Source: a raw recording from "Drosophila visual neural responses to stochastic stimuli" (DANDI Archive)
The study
The authors alter ion channel expression in single cell types of the fly motion-detection circuit and ask how the timing of their signals affects the speed tuning of the direction-selective T4 (light edges) and T5 (dark edges) cells. Mi1 is one of the excitatory inputs to T4.

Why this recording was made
It is one of many, not chosen for its content. By its label (T4T5_GC6f_Mi1) it is a genetic control, with the Mi1 driver but no manipulation. The optic lobe of a living female is imaged by two-photon microscopy (930 nm); T4 and T5 carry GCaMP6f, brighter when calcium rises. Left: fluorescence, fixed contrast. Right: dF/F against each pixel's 25th percentile in this clip, from -38.5% (black) to +306.2% (white), dim pixels damped. The clip covers 0-59.69 s, the first 780 of 11199 raw frames, 4 averaged per frame (about 0.31 s apart, assuming 13 Hz; the series header says 3 Hz). Visual stimuli were used, but their type and times here are not stored. Scale unknown; orientation may be rotated or mirrored. Frames appear already motion-corrected, so margins or jumps can occur; bleaching is uncorrected. Stripes or uniform flicker are probably stray stimulus light.

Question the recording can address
Does T4/T5 calcium fluorescence change during this minute, and if so where and when?

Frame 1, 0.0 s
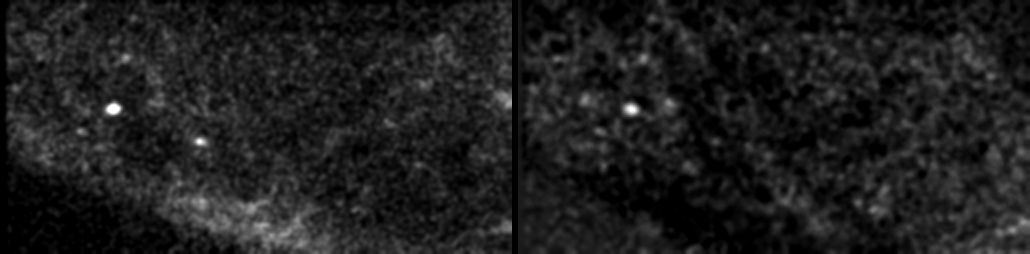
T4 and T5 are the fly's first direction-selective neurons for light and dark edges. T4 dendrites lie in the inner medulla and T5 dendrites in the outermost lobula layer, and both send axons to the lobula plate, where four layers each favour one direction of motion (PMC7069908). From other work, each cell compares inputs from neighbouring points in space that arrive with different timing, and Mi1 gives T4 a fast excitatory signal for brightening. The study alters ion channels in such inputs to ask whether their timing sets speed tuning. In this control Mi1 is unmanipulated, so GCaMP6f should report the circuit's normal calcium.

At the outset most of the labelled neuropil is quiet: fluorescence is faint and grainy. A band along one margin is brighter, yet it sits about 25-40% below its own later resting level over much of its length, so its brightness reflects denser labelled processes, not activity. Two compact spots, perhaps axon terminals or swellings, stand out, but only one is well above its own baseline (by roughly 90%), consistent with high calcium in a single small compartment. The other is bright yet at baseline, so it is probably steadily bright. One frame cannot separate a stimulus response from spontaneous activity, and the lobula plate layers cannot be assigned here.

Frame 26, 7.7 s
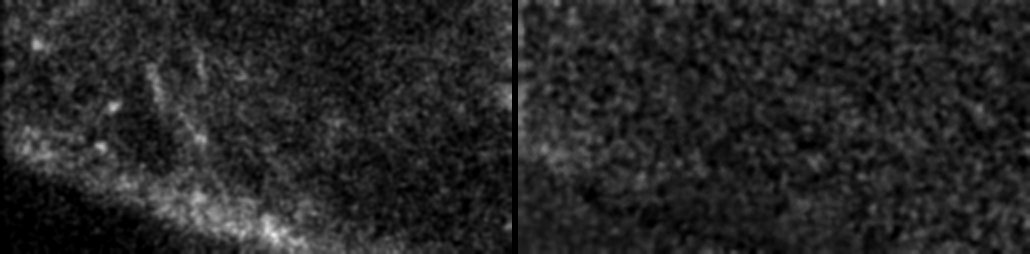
Most T4/T5 processes stay near rest while the tissue settles slowly through focus. The small compartment that began far above baseline stays roughly doubled until about 2.5 s, then fades to about 20% above baseline by 7.7 s. GCaMP6f itself usually decays in well under a second, so calcium here would have to be cleared slowly or renewed by fading activity.

A shift in focal depth is more likely. As the spot fades, thin neurites, probably T4/T5 axons, come into view from 2.5 s, a new spot sharpens, and most of the marginal band climbs from well below its resting level up to it over the same seconds. A change shared by unrelated structures points to the whole tissue moving, so the earlier reading of high calcium in that spot is less secure.

A brief local event does occur: at 0.6 s a few small spots far out in the interior rise by about two-thirds and are gone by 1.8 s, which could be a short calcium burst in one or a few cells.

The dim end of the marginal neuropil shows a diffuse rise that grows from about 3 s, fluctuates near 40-60% from 4.6 s, and has not faded by 7.7 s. This may be modest activity shared by many processes, but drift could also cause it. No strong, widespread T4/T5 response appears.

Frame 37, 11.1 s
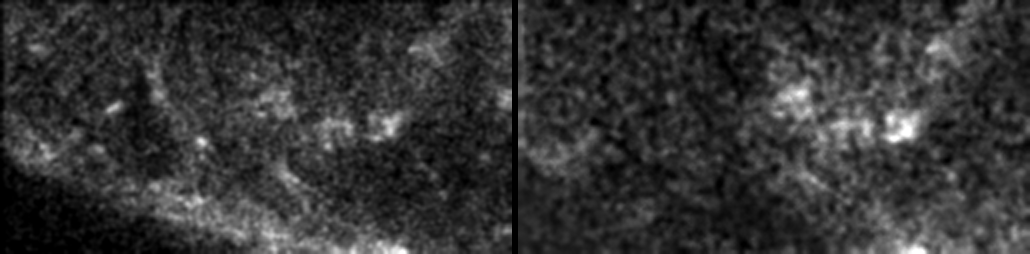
T4/T5 processes now show the first strong calcium signal of the clip, in the interior and at the far end of the margin together. The interior is quiet through 9.8 s and faintly raised at 10.5 s. At 10.8 s one compact patch stands almost three times above baseline, with a tapering extension leading away from the neurites, and by 11.1 s it has given way to a row of separate patches. The rapid onset suits GCaMP6f reporting calcium entry into groups of depolarised dendrites or terminals. Patchiness would be expected if only cells viewing certain points, or tuned to one direction, were driven, but a stimulus cannot be confirmed from this interval alone.

The bright group changes from frame to frame, so activity is passing between neighbouring processes. The far end of the marginal band rises in step, from about 30% at 10.8 s to over 160% above baseline at 11.1 s, while the neurites and spots hold position. That favours real calcium there too, although a thin process that newly appears could reflect some movement in depth.

The dim end of the margin, at the other extreme, peaks at about twice its baseline at 9.8 s and falls by half as the interior brightens, so the two regions do not rise together.

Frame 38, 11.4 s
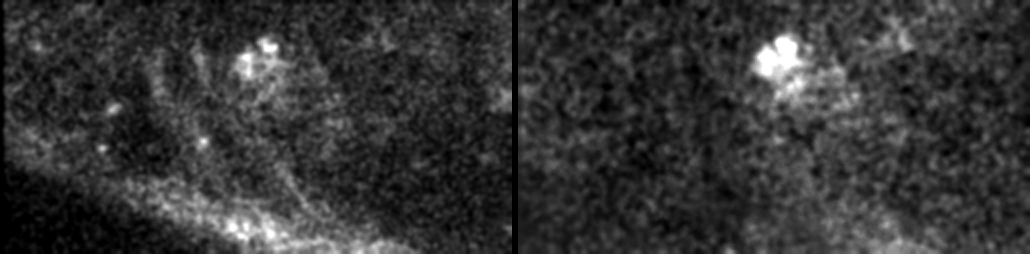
Calcium activity in the neuropil interior has become concentrated in one compact group of T4/T5 processes. A lobed cluster that was near baseline at 11.1 s now reaches the top of the dF/F range and is equally clear in raw fluorescence. It lies just beyond the nearest earlier patch, which persists weakly, while the patches farther along the row have mostly faded. The lobes are probably neighbouring dendrites or terminals of one or a few cells.

The margin advances the same way. Calcium at its far end is already falling, and the stretch next to it, nearer the neurites, reaches its own peak, about 70% above baseline.

This shared order fits activity passing across neighbouring processes, as a moving edge would drive it through the retinotopic map, though so few frames and an unknown stimulus cannot establish that. The strongest earlier patch loses most of its signal within about 0.3 s, which is fast, though possible for GCaMP6f after a brief response.

More thin neurites have appeared, so a small movement in depth may contribute, but the small bright spots hold position.

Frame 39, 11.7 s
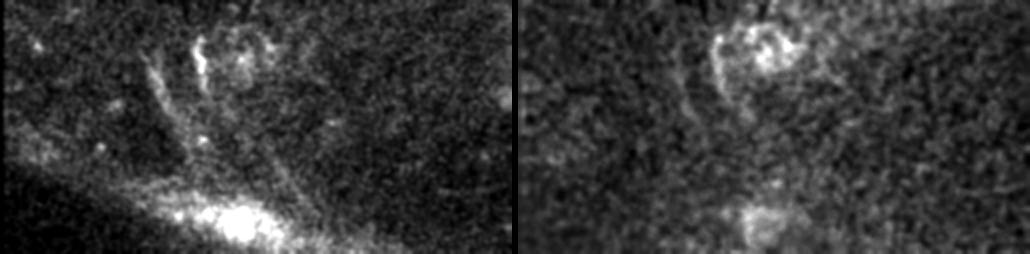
Calcium activity in the compact T4/T5 cluster is spreading sideways while its brightest part fades. The solid lobes of 11.4 s have become a ring of dimmer spots over a slightly larger area, so the group's average signal is still rising although few points remain at the top of the range. New neighbouring processes are probably joining as the first ones decay after a brief burst of calcium entry.

The thin neurite beside the cluster, faint before, brightens strongly in both raw fluorescence and dF/F, and a neighbouring neurite rises more weakly. A patch of the marginal neuropil toward which these neurites run also brightens to about twice its baseline, the next step along the band from the stretch active at 11.4 s. Neurites and patch may therefore be parts of the same active cells. A 0.3 s lag is long for electrical spread within one cell, so the cluster probably belongs to other cells driven earlier. Interior and margin have both moved toward the neurites, which fits sequential recruitment, as by a moving edge.

Refocusing could also brighten thin neurites, and one small spot has dimmed, so drift in depth is not excluded.

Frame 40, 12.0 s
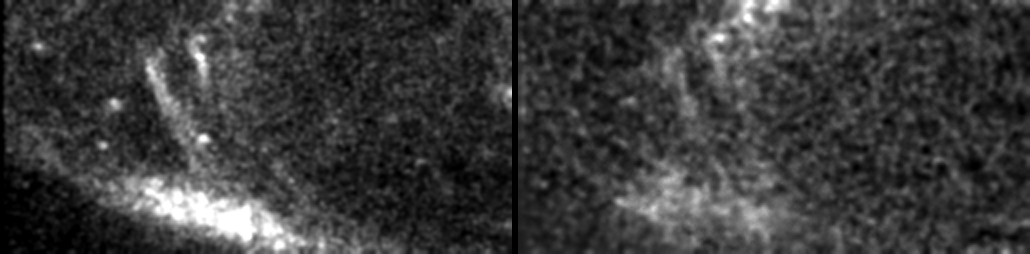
Calcium activity in the T4/T5 processes has moved on again. The compact interior cluster has fallen by half, and the adjoining thin neurite has dimmed except for a small hot spot near its tip, as expected after a brief burst. Strong dF/F now lies just beyond the cluster, farther from the margin and at the edge of the field, so part of the active group may be out of view.

In the marginal neuropil, calcium entry is growing and advancing. The patch of 11.7 s stays high while the stretch where the neurites reach the band, nearly quiet before, jumps to more than twice its baseline. The change looks broad in dF/F only because this stretch is bright at rest; in raw fluorescence it is now the larger signal. Since 11.1 s the peak has stepped along the band in one direction with every frame, as a stimulus crossing the retinotopic map would drive it. The interior patch adds little to this, since it has moved mainly toward the edge of the field.

Another small spot brightens, so a change in depth could contribute, but it would not by itself produce so orderly an advance.

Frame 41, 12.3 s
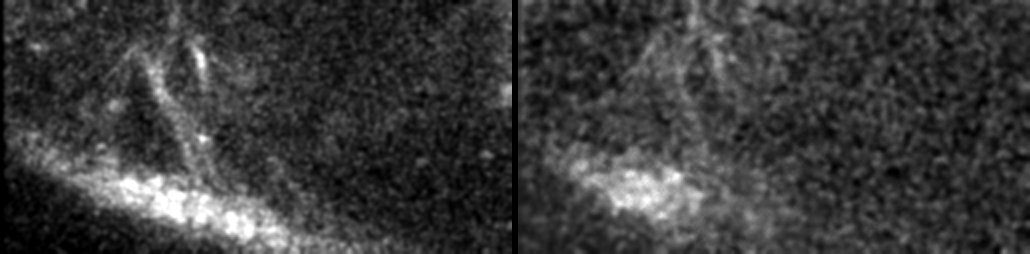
T4/T5 processes in the marginal neuropil now carry the strongest signal, while the interior has largely gone quiet. The patch at the edge of the field seen at 12.0 s is gone within one frame, leaving only faint dF/F along thin neurites, so that burst was brief. In the margin the active stretch peaks at about 170% above baseline just past where the neurites reach the band, and the stretch beyond it, almost silent at 11.7 s, has jumped to about 150%. This probably reflects calcium entering many neighbouring dendrites or terminals.

The stretches the activity has left are declining, so one wave of recruitment has now run along the margin, past the neurites and toward the dim end, always in the same direction since 11.1 s. A single moving edge crossing the eye's map is the simplest driver. Dark areas outside the tissue also brighten slightly, as stray light from a brightening screen would do; the effect is far too small to explain the burst.

Movement in depth is a lesser rival: new fine branches appear beside the neurites and small spots nearby dim, yet the tissue as a whole stays in register.

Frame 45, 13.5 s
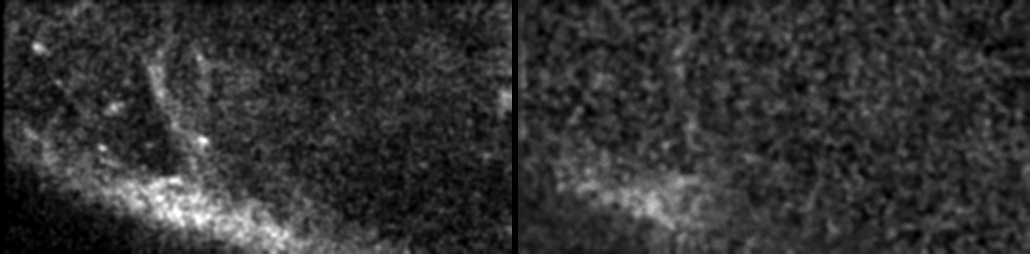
The wave of calcium reaches the last stretch of the margin and then subsides unevenly. The stretch beside the neurites weakens from 12.3 s while the stretch toward the dim end peaks at 12.6 s, about 180% above baseline, stays raised at 12.9 s and drops sharply by 13.2 s. This staggered timing means that different groups of T4/T5 processes were driven in turn, completing a pass along the whole band in about 1.5 s, as a moving edge could do.

The processes beside the neurites decay slowly: they are still about 110% above baseline at 13.5 s, so the margin is far from quiet, whereas interior groups usually lost half their signal within 0.3-0.6 s. Many overlapping responses, or slower calcium clearance, could prolong the marginal signal.

The fine branches seen at 12.3 s are gone by 12.6 s, so the tissue probably shifted slightly in depth at first. From 12.9 to 13.2 s the neurites and spots mostly hold position as the far stretch fades, which favours falling calcium. The dark area outside the tissue keeps its slight extra brightness after the interior has gone quiet, which suggests that the stimulus screen has stayed brighter.

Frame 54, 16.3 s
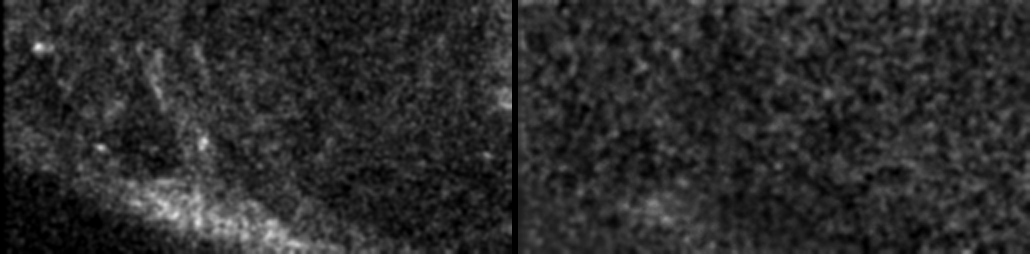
The T4/T5 population is returning to rest, and no new burst appears in the margin or interior. The remaining marginal calcium signal falls mostly between 13.5 and 14.8 s: the stretch away from the neurites is nearly gone by 14.2 s, while processes beside the neurites keep a faint dF/F rise that lingers to 16.3 s. GCaMP6f normally decays faster than this, so the tail probably reflects slow calcium clearance or weak, unsynchronised activity in many overlapping processes, although a small focus offset could also leave such a residue.

The band stays bright in raw fluorescence while its dF/F is low, which supports the first reading that dense labelling, more than activity, makes it bright. Around 14.5 s the neurites blur and a small spot nearby disappears, probably a slight depth shift, yet no strong marginal signal follows. Small movements alone are therefore a less convincing cause of the 12.3 s peak, though a larger shift remains possible.

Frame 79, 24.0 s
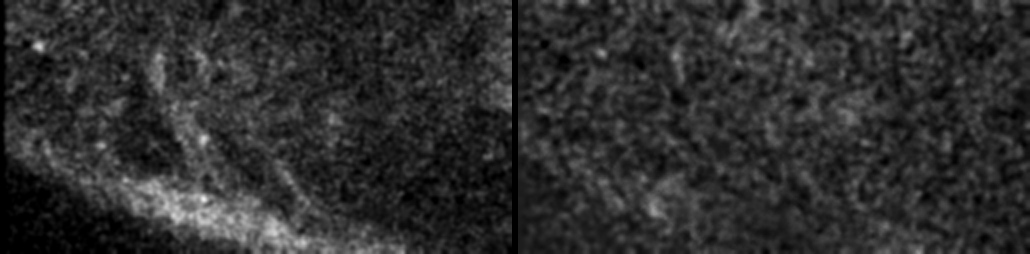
T4/T5 calcium returns as a smaller wave that repeats the route of the one at 11 s. The interior stays near baseline through 22.5 s. At 22.8 s a small branched cluster, with a faint thin process leading away from the margin, rises to about 145% above baseline at the same place where strong activity began at 10.8 s, 12.0 s earlier. At 23.1 s the signal has shifted into a short arc nearer the neurites, and from 23.4 s it spreads into a weak, diffuse glow farther the same way. The shapes suit the arbors or terminals of one or a few cells at a time.

The margin follows in the same order: its far end rises by about half at 23.4 s, and processes beside the neurites are about 55% up by 24.0 s. The neurites and small spots hold position, which favours calcium entry over tissue moving into focus, though a new neurite appears.

A repeat of place, order and direction after a fixed delay makes spontaneous activity unlikely, and in other flies of the series activity also clusters near both times from the start of recording. A stimulus presented on a fixed schedule is therefore the probable cause, although its type is not recorded.

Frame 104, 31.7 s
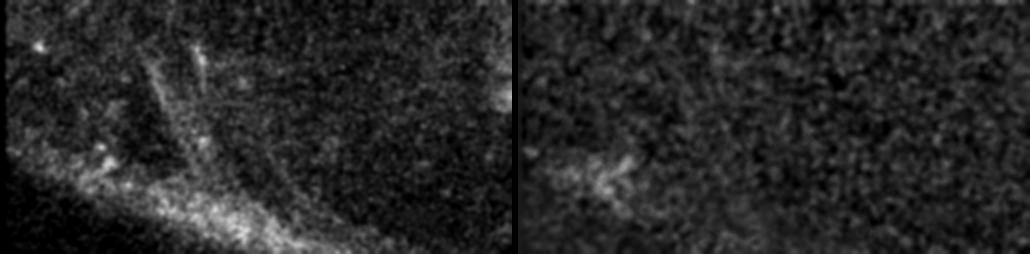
T4/T5 calcium completes its second pass along the margin and then holds at the dimmer end for seconds. Processes beside the neurites are about 65% above baseline at 24.6 s, the next stretch climbs from about 55% at 24.3 s to 125% by 24.9 s, and the extreme end peaks last, at 26.5 s. The interior returns to baseline. The order matches the wave at 12 s, but it is slower and weaker. The dark area outside the tissue dims over the same seconds, as it would if the stimulus screen were darkening. The first wave came as it brightened, so a light edge and then a dark edge moving the same way is a likely pair of stimuli, which would drive T4 and then T5 (PMC5582866).

The extreme end is back to baseline by 29 s, but the stretch next to it stays 70-125% up through 31.7 s. A plateau this long is too slow for one brief GCaMP6f transient, so repeated or unsynchronised activity probably contributes. Tissue displacement is a strong rival: a small cluster of spots beside the band, clear from 26.5 s, stays bright where dF/F persists, so part of the plateau may be a structure that entered focus.

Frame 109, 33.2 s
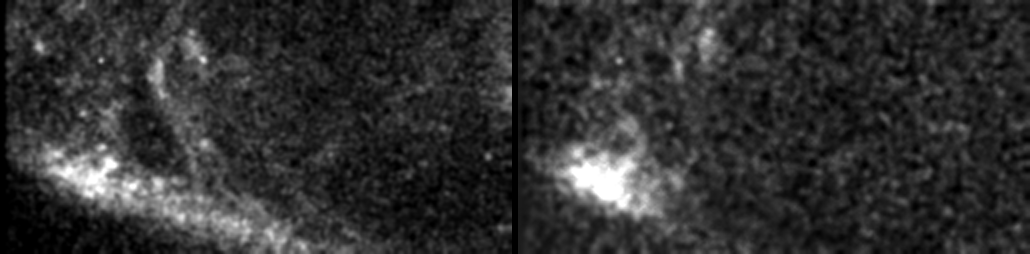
T4/T5 processes at the same end of the marginal neuropil now fire a strong, synchronous calcium burst on top of the lingering plateau. Through 32.6 s that stretch stays about 100% above baseline and only changes shape. At 32.9 s it jumps within about 0.3 s to 250%, with a matching rise in raw fluorescence, and by 33.2 s it exceeds 300% and the burst has spread along the band toward the neurites. The sharp onset suits GCaMP6f reporting calcium entry into many neighbouring dendrites or terminals. The spread probably reflects recruitment of adjacent cells, as a moving stimulus could cause. It starts at the end where the two earlier waves finished and runs the opposite way.

Tissue also moves: the main neurite gains a bend and a new distal piece, its neighbour changes shape, and a steady small spot dims at 33.2 s. Their patchy dF/F is therefore ambiguous, as is a faint loop beside the burst, perhaps a curved neurite or cell-body rim. The burst is already strong at 32.9 s while that spot is still bright, so refocusing alone is a less likely cause.

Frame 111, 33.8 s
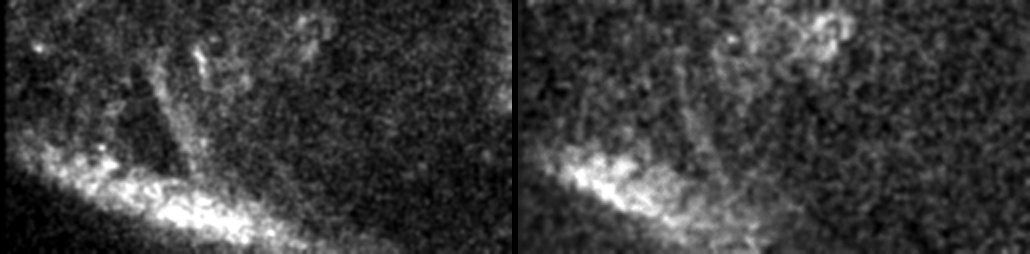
The calcium burst in the marginal T4/T5 processes is spreading along the band while it weakens where it began. At 33.5 s dF/F at the origin shrinks from a solid mass to a strip along the outer edge, while processes toward and beneath the neurites rise. By 33.8 s the origin is dimmer and a weaker rise reaches past the neurite base. Raw fluorescence is now brightest there, but dF/F is modest because that stretch is already bright at rest. Neighbouring cells are probably recruited as the first ones decay, as a moving edge could cause, though no stimulus is confirmed.

The interior joins at 33.8 s: a ring-like cluster and diffuse patches beyond the neurites brighten in both raw fluorescence and dF/F, so activity is no longer confined to the margin. The ring could be a curved arbor or a cell-body rim.

The main neurite brightens distally at 33.5 s, then fades as its neighbour sharpens. This suggests changing depth, which may contribute to the ring and the far marginal rise.

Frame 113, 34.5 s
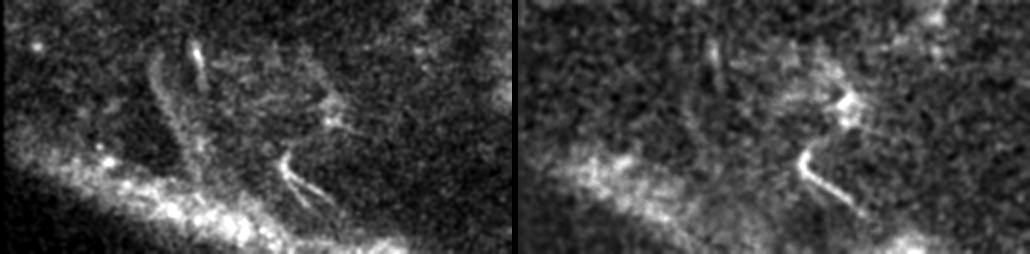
Calcium activity keeps moving through the T4/T5 population, now with the margin and interior shifting the same way. The marginal origin has fallen to about half its peak but is still some 175% above baseline at 34.5 s, while a new patch brightens to about three times baseline farther along the band at the edge of the field. In the interior, the ring breaks into spots at 34.2 s and is replaced at 34.5 s by a bright cluster closer to the margin and a weaker, more distant patch. This parallel progression fits sequential recruitment across a retinotopic map. It runs opposite to the waves at 11 and 23 s and reaches last the places that led then, as an edge moving the other way would do, although the stimulus is not recorded.

A thin forked neurite also lights up by 34.5 s. It points toward the new marginal patch and a faint thread curves from its bend toward the cluster, so all three may belong to the same active cell or cells.

The ring's rapid break-up makes a cell-body rim less likely. The steady spots hold position, but the main neurite changes shape, so a depth shift may help reveal the fork.

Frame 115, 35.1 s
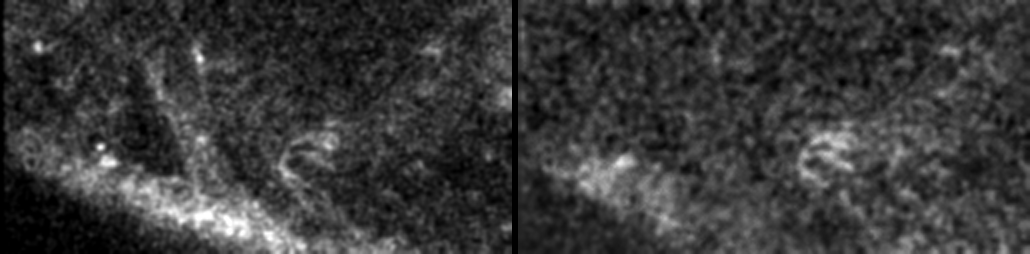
Calcium activity in the interior T4/T5 processes advances once more and then collapses. At 34.8 s the previous cluster gives way to two bright patches farther along in the same direction, and the weak distant patch becomes strong. The bent neurite now joins the nearer patch continuously and extends toward the active marginal patch, which strengthens the suggestion that these belong to the same cell or cells. A second thin process also lights up, running toward the margin. This fits continued recruitment of neighbouring cells, as a moving edge could cause, though the stimulus is not recorded.

By 35.1 s the interior patches have lost about 70% of their signal and the second process is nearly gone. A dimmer, hook-shaped arbor remains at the neurite's bend. The margin lags: the far patch has only halved, to about 100% above baseline, and the origin is still about 140% up. A fall as abrupt as the interior's is possible for GCaMP6f after a brief burst. The steady spots and main neurites hold position, which favours falling calcium, but the hook's new shape suggests that a small depth shift contributes.

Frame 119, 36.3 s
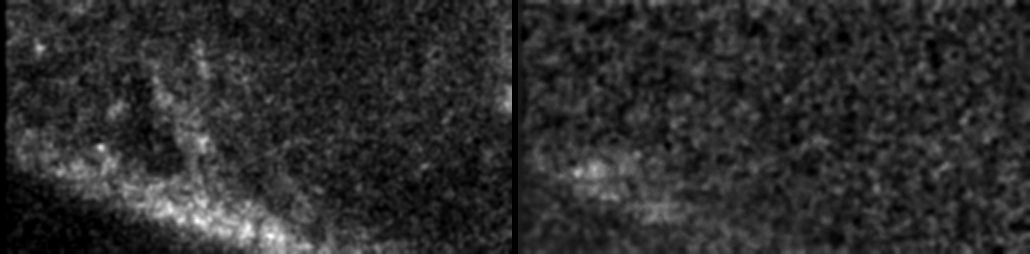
The T4/T5 population is returning to rest, quickly in the interior and slowly at the margin. The hook-shaped arbor loses more than half its signal within one frame: by 35.4 s only a few weak specks remain, and from 36.0 s the interior is near baseline. The thin neurite leading from its bend toward the margin stays faintly visible in raw fluorescence through 36.0 s, with little dF/F. Its persistence suggests that this plane was still roughly in focus, so the hook probably faded mainly because calcium fell.

The marginal origin drops to about 90% above baseline by 35.7 s and then stays there, the level it held before the burst, breaking into a small patch and a fainter one farther along the band at 36.3 s. The burst has therefore ended and what remains is the earlier plateau. Overlapping, unsynchronised responses or slow calcium clearance could sustain it. Some of it could still be displaced tissue, since a spot beside it dims at 35.7 s and returns, and the main neurites blur at 36.3 s.

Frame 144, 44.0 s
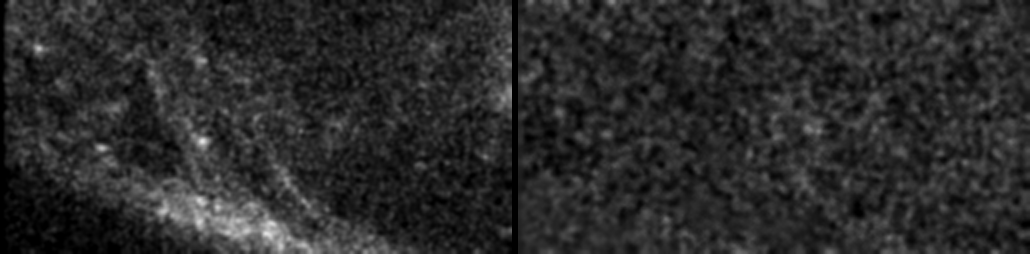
The T4/T5 population settles back to rest, and no strong burst occurs anywhere in the field. The marginal plateau lingers and changes shape: it is diffuse at 37.5 s, a narrow strip along the outer edge at 38.8 s and a ragged patch at 40.0 s. It holds at roughly 65-95% above baseline until about 40.6 s, halves by 41.8 s and is gone by 44.0 s. The patch may reflect weak, unsynchronised calcium activity in overlapping processes, but the edge-hugging strip is also what a small sideways tissue shift would produce. Most of the final decline occurs by 42.8 s while the main neurites remain recognisable, which favours falling calcium.

In the interior, a small hook reappears at 37.5 s near the earlier hook's position, about 50% above baseline, and lingers until about 41 s. A thin neurite running to the margin fades and returns, clearest at 44.0 s as the main neurites dim. These processes probably drift through focus at low calcium, so the hook's earlier loss may have owed more to depth than I suggested.

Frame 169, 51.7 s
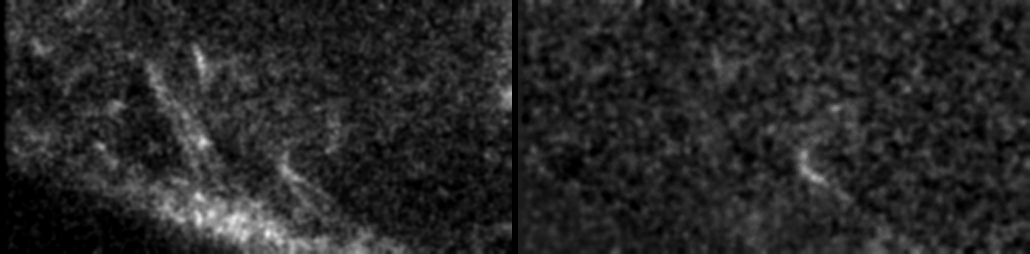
T4/T5 calcium moves through the interior again, about 12 s after the last wave and in the same direction. The hook brightens first, from about 44.9 s. Between 45.8 and 46.2 s a small spot well into the interior lights up, and at 46.5 s dF/F is high from a small marginal patch, through the hook, and along a second segment that reaches the main neurites. The hook is therefore probably a bend or branch point in a longer neurite, or several joined end to end, not the compact arbor I described earlier. At 46.8 s the cluster that was bright at 34.5 s rises to about 180% above baseline and a thin arm extends beyond it, and the far marginal patch peaks at 47.1 s. Most of this is gone by 48 s. The rest of the margin responds little, so the wave is smaller than that at 33 s.

The dark area outside the tissue, brighter than usual since 35 s, dims over these seconds, as a dark edge crossing the screen would make it. T5 cells would be the natural responders.

Tissue movement contributes: at 46.5 s the neurites briefly change shape and a short new neurite appears. At 51.7 s only the hook and its marginal side return, more weakly and off the 12 s rhythm, which fits drift or separate activity.

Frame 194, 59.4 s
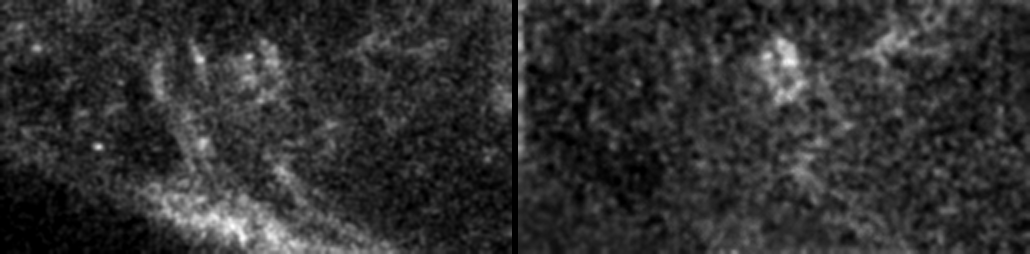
Interior T4/T5 processes fire another wave at the end of the interval, after several seconds near rest. The hook stays 50-85% raised through 53.8 s and reaches baseline only at about 56.5 s, while a faint, angular process beyond it appears and fades slightly later; falling calcium and drift out of focus both remain possible.

At 58.8 s a compact cluster jumps to about 210% above baseline at the same place that led at 10.8 and 22.8 s, exactly 48 and 36 s earlier. At 59.1 s it spreads and weakens while a distant patch and the far end of the margin rise, and at 59.4 s a ring-like cluster beside the main neurites takes over, where the bright cluster of 11.4-11.7 s had been, with a branched patch still active farther away. Activity is thus passing toward the neurites as in the first two waves. The margin's other stretches are still quiet, so this differs from 33 s, when activity began at the margin's dim end and ran the other way.

The recurring place and timing point to a scheduled stimulus. The main neurite bends and the marginal band extends, so displacement may reveal some processes, but the short neurite and small spots stay recognisable.

